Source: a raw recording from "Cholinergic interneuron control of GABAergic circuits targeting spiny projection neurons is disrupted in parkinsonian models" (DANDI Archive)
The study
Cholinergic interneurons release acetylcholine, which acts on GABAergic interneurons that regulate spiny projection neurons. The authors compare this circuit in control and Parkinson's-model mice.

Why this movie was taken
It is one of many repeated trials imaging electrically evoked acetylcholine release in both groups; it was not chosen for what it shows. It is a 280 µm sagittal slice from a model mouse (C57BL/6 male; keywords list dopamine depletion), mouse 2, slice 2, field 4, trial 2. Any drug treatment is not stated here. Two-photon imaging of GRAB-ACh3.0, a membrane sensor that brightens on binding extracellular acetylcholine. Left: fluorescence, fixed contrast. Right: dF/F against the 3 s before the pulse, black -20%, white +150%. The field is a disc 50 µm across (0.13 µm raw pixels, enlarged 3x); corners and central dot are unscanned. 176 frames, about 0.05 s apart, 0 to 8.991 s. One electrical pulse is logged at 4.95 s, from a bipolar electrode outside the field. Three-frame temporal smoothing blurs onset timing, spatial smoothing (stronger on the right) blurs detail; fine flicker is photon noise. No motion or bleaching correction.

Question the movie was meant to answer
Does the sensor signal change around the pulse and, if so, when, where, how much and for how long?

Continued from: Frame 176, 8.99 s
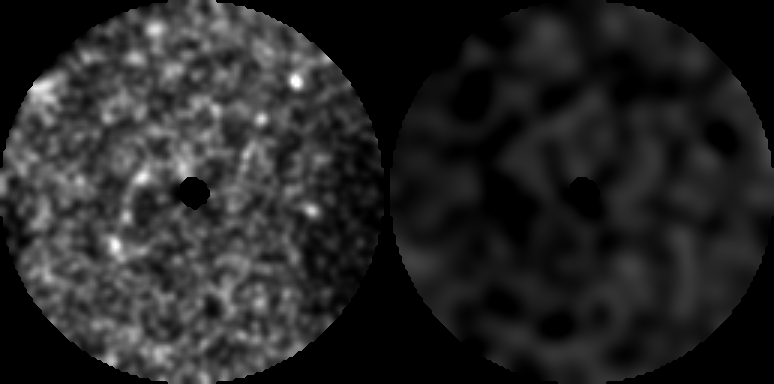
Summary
Striatal cholinergic interneurons fill the neuropil with branched axons. Their acetylcholine acts on nicotinic and muscarinic receptors until acetylcholinesterase and diffusion clear it. From 0 to about 4.8 s no release stood out: brief patches of GRAB-ACh3.0 signal lasted no longer than smoothed photon noise, although weak spontaneous release or a steady tone could be hidden. The whole field dimmed slowly by about 6-7% over this time, most likely bleaching, since control recordings do the same. Around the 4.95 s pulse, the sensor brightened across most of the neuropil together, averaging about 15% dF/F at 4.93 s, 35% at 4.98 s and a peak of about 41% at 5.03 s. The pulse probably fired many cholinergic axons at once, and calcium entry triggered synchronous vesicle release. The signal fell to about 19% by 5.19 s, 10% by 5.29 s and 5% by 5.45 s, and regained its pre-pulse level by about 5.8 s, as expected when clearance follows one brief burst. No second release or clear undershoot appeared through 8.99 s. The slight late dimming is probably bleaching too.

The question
Yes. The sensor signal rises around the pulse, and this movie shows that clearly. It averages about -1% through 4.83 s, 15% at 4.93 s and 41% at its 5.03 s peak, is just under half that by 5.19 s, and is down to a tenth of the peak by about 5.5 s. The main response therefore lasts about 0.5 s, with a small tail to about 0.85 s after the pulse. It is field-wide, but weaker in the dim flank and in the dark oval. The centre leads the margins by a fraction of a frame, both rising and falling; other fields, including controls, show the same lead, so it is probably scan order and not a spreading wave. Exact onset and fine spatial order are only partly answered: smoothing makes the rise seem to precede the pulse and hides single release sites. One trial cannot show a Parkinson's-model effect: two control fields peaked higher, at about 73-77%, but so did another slice from this same mouse, at about 88%.

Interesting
1. The signal halves in roughly 0.15 s after its peak. Fast acetylcholinesterase clearance could keep nicotinic signalling brief, but diffusion and sensor unbinding also shape the decay. The fast fall is clear; its cause is uncertain. Inhibiting the enzyme lengthens this sensor's single-pulse signal in other striatal slices [PMC13449880], so a low dose of a cholinesterase inhibitor should slow it here if clearance is limiting. Two control fields halved in about 0.13-0.17 s and the other slice from this mouse in about 0.23 s, so this decay is not unusual.

2. The dark oval and dim flank respond weakly. The oval, about 4 by 8 µm with a sensor-rich strand passing along it, may be part of a soma, a thick dendrite or a capillary with little exposed sensor; the flank may express less sensor or receive less acetylcholine, and the dF/F display damps dim tissue, exaggerating its weakness. I am moderately confident of the weaker response, not of its cause. Saturating acetylcholine would test sensor capacity, while a structural or vessel dye could identify the oval.

3. No rebound release or clear undershoot follows the burst. The interneurons may not pause, or tone may be too low to reveal a pause. Confidence is low from one noisy trial. Averaging trials, correcting for bleaching, recording interneuron firing, and blocking muscarinic autoreceptors (with a control for direct antagonist effects on the sensor) would help.

